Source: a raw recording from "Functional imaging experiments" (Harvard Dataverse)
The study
The authors use two-photon imaging of one mushroom body output neuron type per fly (MBON03, MBON04 or MBON22) in 27 head-fixed adult female Drosophila on an air-supported ball. Each fly has five 5-min trials: alone, before, during, and 1 h and 2 h after a second fly enters. The collection allows comparison across trials, neuron types and housing; the alone trial is each fly's control.

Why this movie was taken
It is trial 2 of 5 for a fly inferred from its label to be single-housed; the second fly is in a waiting room, out of sight. Neurites of MBON03 (MBON-beta'2mp) are shown in three panels of one field: GCaMP6s calcium signal (top, green); GCaMP6s dF/F (middle, black 0 or less to pale yellow 1.5 or more; F0 is each pixel's 20th percentile); tdTomato, a calcium-insensitive structural marker (bottom, magenta). Single plane, 0.311 µm/pixel, 300 frames 1.00 s apart (0 to 300.6 s), each the mean of 8 raw frames. No timed stimulus; walking is not shown. Images are rigidly aligned and smoothed, with edges filled by reflection. Focal drift, deformation and bleaching are uncorrected, so changes shared with tdTomato may not be calcium. The authors excluded the first minute because laser onset appeared to affect fluorescence.

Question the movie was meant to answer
Does calcium in MBON03 neurites change over this trial, when and where, and is any change independent of tdTomato?

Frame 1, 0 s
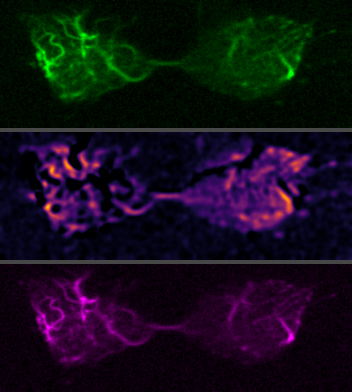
MBON03 is a glutamatergic mushroom body output neuron, one per hemisphere. From other work, its dendrites in the β'2m and β'2p compartments gather input from α'/β' Kenyon cells, and PAM dopamine neurons can reweight those synapses. Its output therefore carries a learned or state-dependent bias on approach and avoidance rather than raw odour identity. Spikes and synaptic drive admit calcium, which brightens GCaMP6s within a fraction of a second and fades over a second or more; at one frame per second, slow activity is followed but single spikes are not. With the second fly hidden, this trial probes ongoing activity before the encounter.

Two arbors, probably one per hemisphere, are joined by a thin neurite crossing the midline. Thick branches dominate one, while fine processes fill the other more diffusely; both reporters mark this same skeleton, and a single plane cannot assign dendrite and axon.

GCaMP6s is above its low baseline across the diffuse arbor and along the bridge, compatible with raised calcium. In the branched arbor, however, raised strips lie against black ones along the same branches, which suggests neurites offset from their baseline position. This also falls in the excluded laser-onset minute, so an active state is not yet established.

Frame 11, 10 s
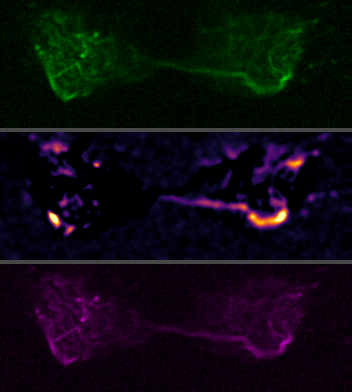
The brain probably shifted in depth between 9 and 10 s, carrying a different slice of MBON03 into focus. In both reporters, the branched arbor loses its thick branches and the loop leading to the midline, while a smooth neurite appears in the other arbor, continuing from the bridge and curving along the arbor's margin. Neurites do not retract and regrow within a second, and calcium cannot redraw tdTomato. In head-fixed flies, pushing with the legs, proboscis extension or gut contractions can displace the brain this way, but no behaviour is shown here to identify the cause.

The curved neurite's very high dF/F therefore mostly reports membrane entering pixels that were dim at baseline, and the black area beside the bridge reports membrane leaving them; neither demonstrates excitation or silencing.

Before the shift, GCaMP6s changed more than tdTomato. It rose by about a tenth in both arbors over the first 1 to 2 s and then fell by about a fifth by 7 s, while tdTomato changed by less than a tenth. MBON03 calcium may have surged and eased as scanning began. The same fly's alone trial also starts high and declines over the first seconds, so the laser's onset is a likelier trigger than a spontaneous bout.

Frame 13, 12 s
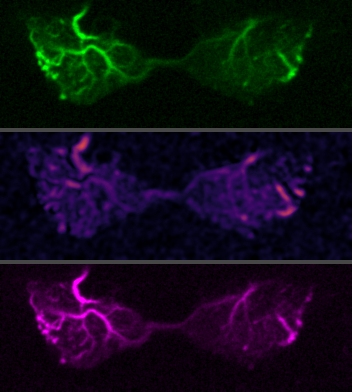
The brain has moved back through its earlier depth and beyond it, so MBON03 is now seen in a different slice from the one at the start. At 11 s the midline loop and fine curled processes of the first 9 s return in both reporters and the long curved neurite of the other arbor fades into a diffuse band. By 12 s the thick entry branch and transverse branch of the branched arbor are sharp, although they were blurred or absent before the excursion. This quick reversal strengthens the displacement reading: tissue pushed briefly, probably by a body movement, which then relaxed past its starting position.

With the neurites closer to their usual position, the large dF/F extremes disappear, as expected if they were not excitation or silencing. GCaMP6s remains modestly above baseline through both arbors and the bridge, but lower than at the start, which could be mild tonic calcium or simply early fluorescence before bleaching. The stronger strips beside dark edges at the diffuse arbor's lateral end suggest a small remaining offset. No calcium event independent of tdTomato is established.

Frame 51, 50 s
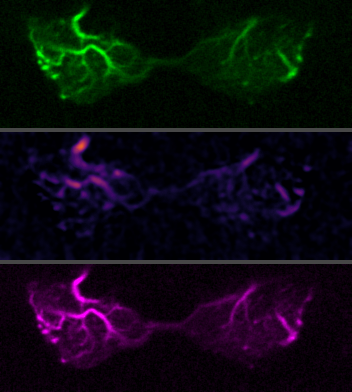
MBON03 calcium probably fell toward baseline in both arbors between 48 and 50 s, ending an elevation that began around 25 s. GCaMP6s is low at 24 s, climbs through the diffuse arbor by 29 s and stays modestly raised until about 48 s. Mean dF/F in that arbor's fine neurites then halves by 50 s, while tdTomato there hardly changes. A bilateral fall would fit reduced common input from Kenyon or dopamine neurons, or reduced spiking, but neither is observed. Steady bleaching, raised earlier, cannot explain a signal that rises again and holds for about twenty seconds before dropping.

Movement still complicates this. At 18 s, thick branches shift in both reporters, and their intense dF/F is mostly membrane entering dim pixels. The rise at 25 s coincides with a change to the midline-loop slice, and the fall with a return toward the thick branches, so focus exaggerates both. However, at 21 and 50 s tdTomato shows nearly the same slice and brightness, and GCaMP6s is roughly a tenth lower at 50 s, favouring a real but smaller calcium drop. Laser onset remains an alternative.

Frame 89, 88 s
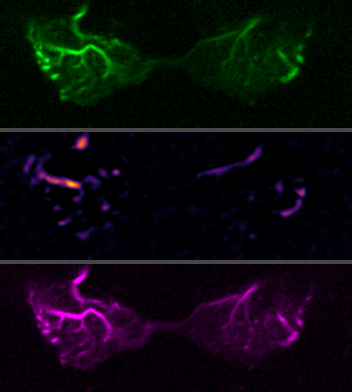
MBON03 calcium very probably rose in both arbors between 63 and 65 s, stayed high to about 73 s, then fell back by 88 s. This is the strongest candidate so far for activity independent of tdTomato. GCaMP6s climbs through the fine neurites and the bridge within about two seconds. The signal weakens through 75 and 82 s and is almost gone at 88 s.

The brain changed depth just before this onset, between 61 and 64 s, from the thick-branch slice to the midline-loop slice, and moved back around 80 to 82 s, so the size seen across those shifts is uncertain. Within the loop slice, however, 63 and 73 s can be matched closely. GCaMP6s is higher at 73 s by nearly half in the diffuse arbor and by about a quarter in the branched one, while tdTomato differs by only a few percent. The thick branches' intense dF/F at 82 and 88 s is largely refocusing, shared with tdTomato.

A bout lasting many seconds across both sides suggests a shared slow drive, perhaps Kenyon cell input or dopamine-related state, neither of which is observed. Its reversal after the first minute argues against bleaching or laser onset as the sole cause, and makes the earlier fall more plausibly part of a fluctuation. The displacement just before the onset would fit a movement-linked drive, but no behaviour is shown.

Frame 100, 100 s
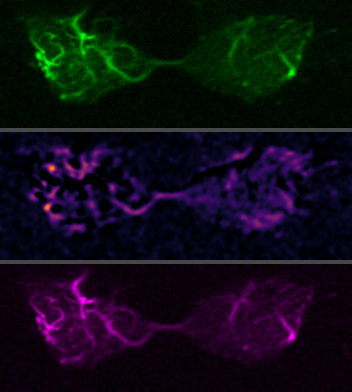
MBON03 calcium probably rose in both arbors between 95 and 96 s, ending a quiet stretch that began around 84 s. GCaMP6s sinks a little further from 88 to 95 s, while diffuse tdTomato stays almost steady. At 96 s GCaMP6s jumps by roughly a fifth in the branched arbor and more than a quarter in the diffuse one. tdTomato is nearly unchanged and still shows the thick-branch slice, so refocusing explains this onset poorly.

Only after that, by 97 s, do the midline loop and curled fine processes replace the thick branches in both reporters, so the black tracks mark membrane that moved away. The bridge brightens at this step in both reporters, and its calcium cannot be separated there. From 98 to 100 s the slice stays similar, while GCaMP6s climbs by about a tenth in the diffuse arbor and bridge and tdTomato by only a few percent. Faint dF/F also rises outside the neurites, so part of the gain may be a shared brightness change.

The onset preceding the main displacement suggests that shared input arrived first, with body movement a possible companion. Raised signal still accompanies the loop slice for most of this bout, so focus may add to its size.

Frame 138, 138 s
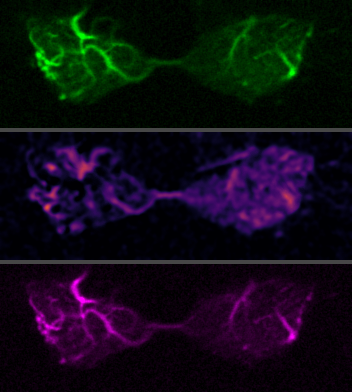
MBON03 calcium very probably fluctuates across both arbors. The signal fades from about 104 s and is near baseline in the diffuse arbor by 112 s. It then rises abruptly at 113 s, holds to about 122 s, sags by 126 s and rises abruptly again at 127 s, staying high through most of the time to 138 s. Each onset takes about a second, and GCaMP6s in the diffuse arbor gains roughly a third while tdTomato there gains only about a twentieth. At 113 and 138 s the tdTomato skeletons nearly match, yet GCaMP6s is higher at 138 s by about a quarter in the diffuse arbor and more in the bridge, with little difference in the branched one. The space outside the neurites stays dark, against a general brightness change.

The concern that raised signal merely tracks the loop slice now weakens: at 119 s both arbors are bright while the thick branches are in focus. Focus still shifts, with both onsets accompanied by a move toward the loop slice and black tracks near 132 s marking displaced membrane, so the branched arbor's hot spots remain unreliable.

Elevations on both sides suggest a shared drive, perhaps Kenyon cell input or a dopamine- or movement-linked state. None is observed, and no second fly is visible to explain them.

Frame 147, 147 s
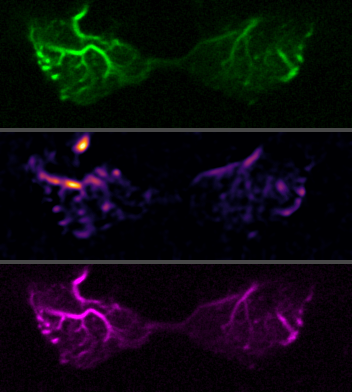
MBON03 calcium very probably fell back toward baseline between 141 and 147 s, ending the elevation seen at 138 s. GCaMP6s stays raised in both arbors and the bridge until 141 s. By 143 s it weakens through the diffuse arbor's fine neurites, while tdTomato keeps nearly the same slice and brightness, so this first part of the fall is hard to blame on focus. The decline continues through 145 s, and by 147 s the bridge is near baseline although tdTomato still marks it. Most of the diffuse signal halves within about two to three seconds, which the slow clearance of GCaMP6s could account for if synaptic drive stopped abruptly; a more gradual waning cannot be separated from this.

The brain shifts slightly by 144 s and more by 147 s, bringing the branched arbor's lateral thick process into focus in both reporters. That process's intense dF/F, and the milder streak along the other arbor's upper branch, therefore mostly report membrane entering dim pixels, not local excitation. The depth change may also exaggerate the final loss of diffuse signal.

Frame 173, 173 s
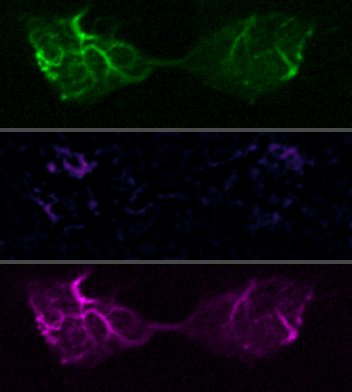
MBON03 calcium very probably rose in two bouts and then settled to its baseline. GCaMP6s climbs through both arbors and the bridge between 147 and 151 s, weakens by 156 s and is nearly gone by 160 s. A smaller rise, seen at 164 s, has mostly faded by 169 s. By 173 s dF/F is almost zero in both arbors.

The brain shifts between slices throughout, so the thick branches' hot spots at 160 and 169 s again mostly report refocusing. However, tdTomato shows similar midline loops and curved branches at 151 and 173 s, while GCaMP6s is high only at 151 s. This further weakens the earlier concern that the loop slice itself produces raised signal.

Both arbors rising together, the second time more weakly, fits intermittent shared input. Because calcium and brain position often change together, that input may be linked to movement, but no behaviour is shown to test this.

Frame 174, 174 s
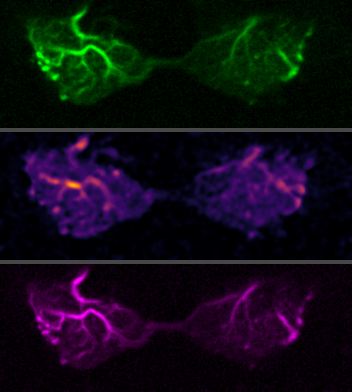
MBON03 calcium very probably rose abruptly in both arbors between 173 and 174 s, just as the brain changed depth. GCaMP6s goes from near baseline to a moderate elevation through the fine neurites on both sides, gaining about a third, while tdTomato's diffuse signal gains only about a tenth in the branched arbor and a twentieth in the diffuse one. Focus therefore adds a little to the rise but does not explain it, as thick-branch slices at 160 and 169 s carried little diffuse signal.

The hottest segments are different. The transverse thick branch comes into focus in tdTomato as the midline loop fades, so its intense dF/F mostly reports membrane entering dim pixels.

The bridge joins weakly: its GCaMP6s gains about a sixth although its tdTomato dims by a similar fraction as it leaves focus, so defocus hides part of the calcium there.

A bilateral onset within about a second fits a sudden shared input. Its coincidence with displacement is compatible with a movement-linked drive, but a single time point cannot separate that from residual focus effects.

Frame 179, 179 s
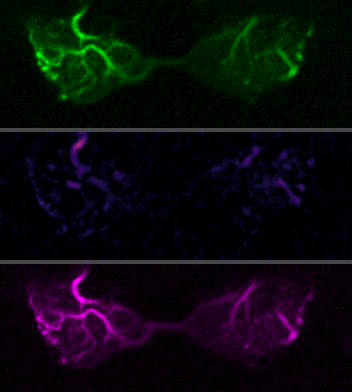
MBON03 calcium very probably fell back to baseline in both arbors between 175 and 179 s, which strengthens the reading of the 174 s rise as a real transient. GCaMP6s dF/F in the fine neurites largely holds until 175 s, drops by about a third at 176 s and by more than half at 177 s, and is nearly gone by 178 to 179 s. tdTomato keeps the same thick-branch slice, and its diffuse signal dims by only a few percent, so refocusing explains the fall poorly.

A rise within about a second followed by a decay of several seconds fits a brief shared drive, with the sensor's slow clearance and perhaps some waning spiking shaping the tail. The bridge stays faintly raised until 176 s and fades with the arbors, so it probably shared the transient.

The transverse thick branch stays hot until 177 s, after most diffuse signal has faded, as expected of membrane offset. Its later fall may mix calcium loss with the small shift back toward the loop slice at 179 s.

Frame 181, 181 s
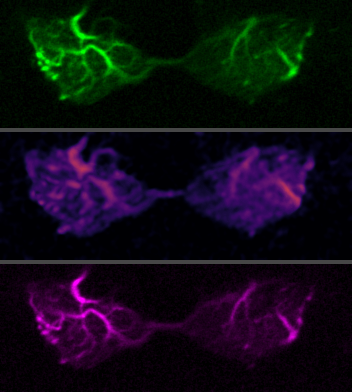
MBON03 calcium rose again in both arbors and the bridge between 179 and 181 s, the cleanest onset so far. Most of the rise happens within the first second. By 181 s GCaMP6s has gained about a quarter in the branched arbor and about two fifths in the diffuse arbor since 179 s, while tdTomato shows nearly the same slice and changes by only a few percent in both arbors. A small shift at 180 s leaves dark edges beside the thick branches, but by 181 s the slice has returned and GCaMP6s is higher still, so refocusing cannot explain the rise.

A fine curled process medial to the branched arbor's thick entry branch also brightens in GCaMP6s while its faint tdTomato signal stays the same, as expected if calcium brightens a thin neurite. The thick branches remain hottest, probably calcium added to the offset already present at 179 s.

The bridge joins more clearly than at 174 s, although part of its gain is shared with tdTomato. With onsets about six seconds apart, MBON03 probably receives repeated bursts of shared drive, whose source is not observed.

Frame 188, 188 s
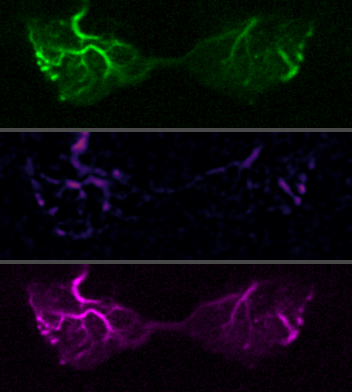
MBON03 calcium very probably fell back to baseline in both arbors between 182 and 188 s, completing a transient that peaked around 181 to 182 s. GCaMP6s first fills the medial end of the diffuse arbor and the bridge at 182 s, then drops most steeply over the next two seconds, to about half by 184 s, and is almost gone from the fine neurites by 187 s. From 182 to 188 s GCaMP6s falls by about a quarter to a third, whereas tdTomato keeps nearly the same slice and its diffuse signal dims by less than a tenth, so neither focus nor bleaching explains most of the fall. The curled process also fades with the transient, supporting calcium as what revealed it.

The shape repeats the 174 to 179 s event: a fast onset, then a fall over a few seconds, as expected if a shared burst of input stops and GCaMP6s clears. The signal left in the thick branches and along the diffuse arbor's upper branch is probably mostly a small depth offset, since that branch also sharpens in tdTomato; slower calcium clearance from thick neurites could contribute.

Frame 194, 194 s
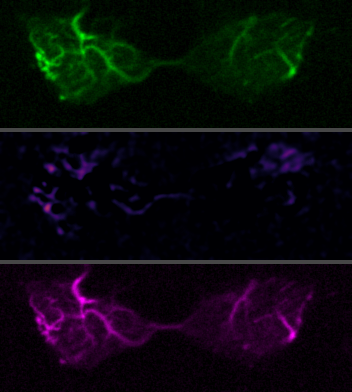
MBON03 stayed quiet, with calcium near its baseline across the fine neurites of both arbors from 188 to 194 s. The thick branches remained raised at 190 and 191 s, several seconds after the last transient, so the depth offset suggested earlier explains their residual signal better than slow calcium clearance does. Their dimming by 192 s probably reflects the slice starting to shift.

Between 192 and 193 s the brain moved, bringing the midline loop and curled lateral processes into focus in both reporters. The new dF/F spots there mostly mark membrane entering dim pixels. The broader patch at the diffuse arbor's upper lateral edge also coincides with fine streaks emerging in tdTomato; local calcium remains possible but unsupported.

This shift lacks the widespread rise seen at 174 s, at least through 194 s. The loop slice therefore does not itself create elevated signal, and brain displacement is not always accompanied by MBON03 activity, loosening the proposed movement link.

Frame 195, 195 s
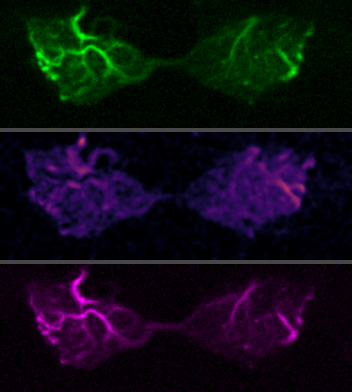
MBON03 calcium very probably rose abruptly in both arbors between 194 and 195 s, ending about seven quiet seconds. GCaMP6s gains roughly a quarter in the branched arbor's fine neurites and more than two fifths in the diffuse arbor's, while tdTomato's diffuse signal gains only a few percent. The curled process medial to the thick entry branch brightens again, as it did at 181 s, with no matching gain in its faint tdTomato trace, as expected if calcium reveals it.

The brain also changed depth: the midline loop fades and the transverse thick branch sharpens in both reporters, so hot thick segments may mix calcium with displaced membrane. The bridge rises weakly in GCaMP6s even as it defocuses in tdTomato, so it probably shares the calcium rise, with its size underestimated.

This closely repeats the 174 s onset, favouring a recurrent, shared burst of input. Activity followed the 192 to 193 s shift by about two seconds and accompanied this further shift, so a delayed movement- or arousal-linked drive remains possible, though movement is unobserved.

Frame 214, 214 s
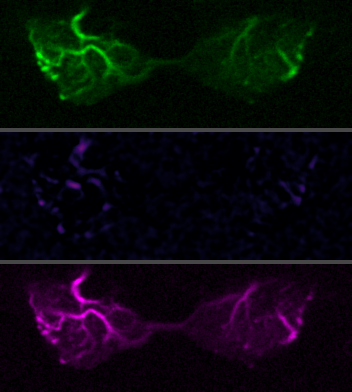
MBON03 calcium very probably stayed raised in both arbors from 195 to 201 s, then dropped by nearly half at 202 s and faded unevenly by 205 s, a longer elevation than the 174 and 181 s transients. Further bursts of shared input arriving before GCaMP6s cleared could have prolonged it. The dip in the diffuse arbor at 197 s coincides with a brief move to the thick-branch slice, so it is not clear evidence for separate bursts. The bridge, only weakly raised at 195 s, strengthens to 199 s and stays raised until 201 s, so activity probably reached the commissural neurite too. The curled process fades with the fall, as in the earlier transient.

A weaker bilateral rise appears around 207 to 208 s and is gone by 211 s, probably a smaller burst. Its hottest thick segments may partly reflect a small depth offset.

By 214 s the fine neurites are at baseline, with GCaMP6s a quarter to a third below its 195 s level, although tdTomato shows nearly the same slice as at 195 s and almost the same diffuse brightness. This matched comparison makes focus a poor explanation for the overall fall and strengthens the calcium reading of the 195 s onset.

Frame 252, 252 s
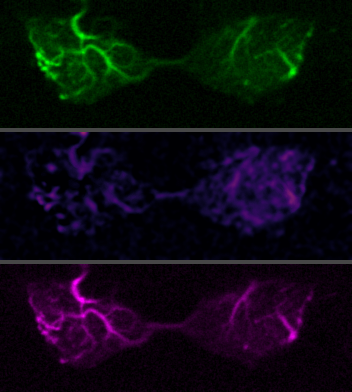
MBON03 very probably stayed quiet for about 35 seconds, its longest lull so far, then became active again abruptly at about 250 s. From 214 to 249 s GCaMP6s shows no bilateral elevation at any time. Instead it sinks slowly below its low baseline, by about a fifth to a quarter in the diffuse arbor, while tdTomato there dims by only about a twentieth. This suggests that resting calcium drifted down, with bleaching a minor part.

Between 249 and 250 s GCaMP6s gains about a quarter in the branched arbor and about half in the diffuse one, and tdTomato only a few percent. The bridge follows over the next few seconds. By 252 s the signal fills the diffuse arbor's fine neurites and is more patchy in the branched arbor, where a modest slice shift leaves black patches, so the apparent asymmetry is unreliable. This reversal rules out bleaching as the cause of most of the decline.

The brain made a brief excursion to the loop slice at 216 s without any rise, and a smaller shift just before activity returned. Displacement alone therefore neither creates the signal nor reliably accompanies a bout. A movement- or arousal-linked drive remains possible, but behaviour is unobserved.

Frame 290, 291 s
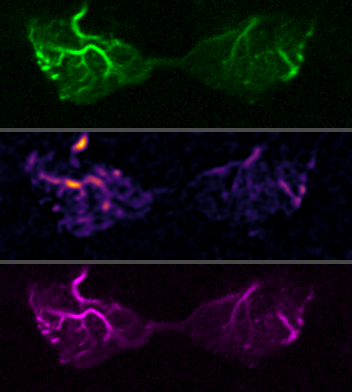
MBON03 calcium very probably rose in separate bilateral bouts rather than staying raised. The first peaks around 255 to 257 s and has largely faded by 260 to 264 s. A second starts at about 265 s, stays high with small dips and reaches its maximum near 277 s, then falls to baseline by 284 to 285 s. In each bout GCaMP6s fills the fine neurites of both arbors and the bridge. At 277 s tdTomato shows nearly the same slice as at 271 s and brightens by only a few percent, while GCaMP6s gains about a sixth. From 277 to 285 s GCaMP6s falls by about a third, against less than a tenth in tdTomato. Bleaching cannot produce such late rises, and refocusing explains them poorly. Repeated or prolonged shared input would fit.

The branched arbor's patchy signal at 252 s evens out by 277 s, supporting the view that the asymmetry then was unreliable. The brain also shifts briefly to the thick-branch slice near 274 s, during the climb to the peak, so the hot transverse branch there mostly reports displaced membrane.

A smaller rise follows from 286 to 290 s, stronger in the branched arbor. tdTomato gains too as the transverse thick branch refocuses, so only part of it is probably calcium. By 291 s it is fading, and the bridge is too defocused to judge.

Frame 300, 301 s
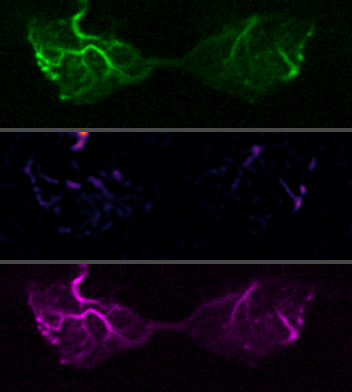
MBON03 calcium very probably went through one more bilateral transient, rising from 292 s to a peak near 294 s and returning to baseline by 297 to 298 s. The weak signal at 291 s was still fading from the smaller rise before it: GCaMP6s drops to a low at 292 s and then spreads again through the fine neurites of both arbors and faintly along the bridge. The brain shifts at the same time, away from the thick-branch slice at 292 s and back to it at 294 s, so the rise is partly refocusing. At 291 and 294 s, when the slices match, GCaMP6s is higher at 294 s by about a sixth in the branched arbor and more than a quarter in the diffuse one, while tdTomato is brighter by less than a tenth. From 294 to 298 s GCaMP6s falls by about a third and tdTomato by about a tenth, so calcium very probably accounts for most of the fall. The curled process brightens briefly in GCaMP6s.

At 296 s the diffuse arbor keeps slightly more signal than the branched one; the two sides may decay differently, but residual displacement could also do this. The thick segments still raised at 301 s are probably offset membrane.

MBON03 thus ends the trial quiet, after recurrent bilateral bouts with no second fly visible. Shared synaptic drive, perhaps linked to internal state or movement, remains the likeliest but untested source.

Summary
MBON03 pools β'2 Kenyon cell input, which dopamine can reweight (known from other work), and turns it into a glutamatergic bias on approach or avoidance; in other flies its activation drives avoidance together with related neurons (PMC4416108). GCaMP6s follows its slow calcium; tdTomato shows where its membrane lies. Here, two arbors joined across the midline alternated between quiet and bilateral calcium elevations with no second fly visible. Early changes are confounded by laser onset and brain displacement, such as the large excursion at 10 to 12 s; the decline over the first seconds also appears in this fly's alone trial. After the first minute, bouts began abruptly near 65, 96, 113, 127, 149, 164, 174, 180, 195, 250, 265 and 293 s. The cleanest transients, at 174 and 180 s, rose within one to two seconds and fell over several. A longer elevation ran from 195 to about 201 s. A lull from about 211 to 249 s, with only slow decline, separated these from bouts peaking near 256, 277 and 294 s, and the trial ended near baseline. Intermittent shared input is the likeliest source, but none was observed.

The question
The movie answers partly. MBON03 calcium very probably changes repeatedly, throughout the fine neurites of both arbors and often along the bridge. Matched slices show this best: from 195 to 214 s GCaMP6s falls by a quarter to a third, while tdTomato changes by less than a twentieth. The 63 to 73, 95 to 96 and 179 to 181 s comparisons agree. These changes are largely independent of tdTomato, although refocusing adds to several, including those near 174 and 294 s. Hot thick branches, and the streaks beside black tracks at 0 and 100 s, mostly are not: they reflect displaced membrane. The alone trial of the same fly shows similar bilateral bouts after a long quiet period, so the hidden fly is not needed to produce them. Exact amplitudes, dendrite versus axon, cause, and whether the hidden fly modifies the bouts remain unresolved without behaviour and more flies.

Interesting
First, the two arbors rise together. Their second-to-second GCaMP6s changes remain strongly correlated at zero lag after tdTomato changes are removed (r about 0.8). This could mean common input. In other flies, each MBON03 sends its dendrites to the lobe opposite its cell body (PMC4273437), so the arbors probably belong mainly to different cells, but processes of both may mix. I am fairly confident of the synchrony, not its cause. Single-cell labelling, faster volumetric imaging and one-sided silencing would test it.

Second, brain displacement tends to precede the onsets. In the two seconds before the twelve bouts, slice changes averaged about one and a half times their usual size, yet shifts at 192 to 193 s and 216 s brought no immediate rise. MBON03 may follow arousal or some movements. Confidence is low, since this is one trial and displacement also distorts dF/F. Aligning calcium to ball and proboscis tracking, with a GFP control, would test it.

Third, onsets come six to about thirty seconds apart, then a long lull precedes 250 s, during which GCaMP6s sank by up to about a quarter while tdTomato dimmed far less. Input may switch between bursting and quiet states, with resting calcium drifting down in the quiet. Confidence is low to moderate in one fly. Longer recordings across flies, with simultaneous Kenyon cell or dopamine imaging, would show whether bouts recur and what drives them.

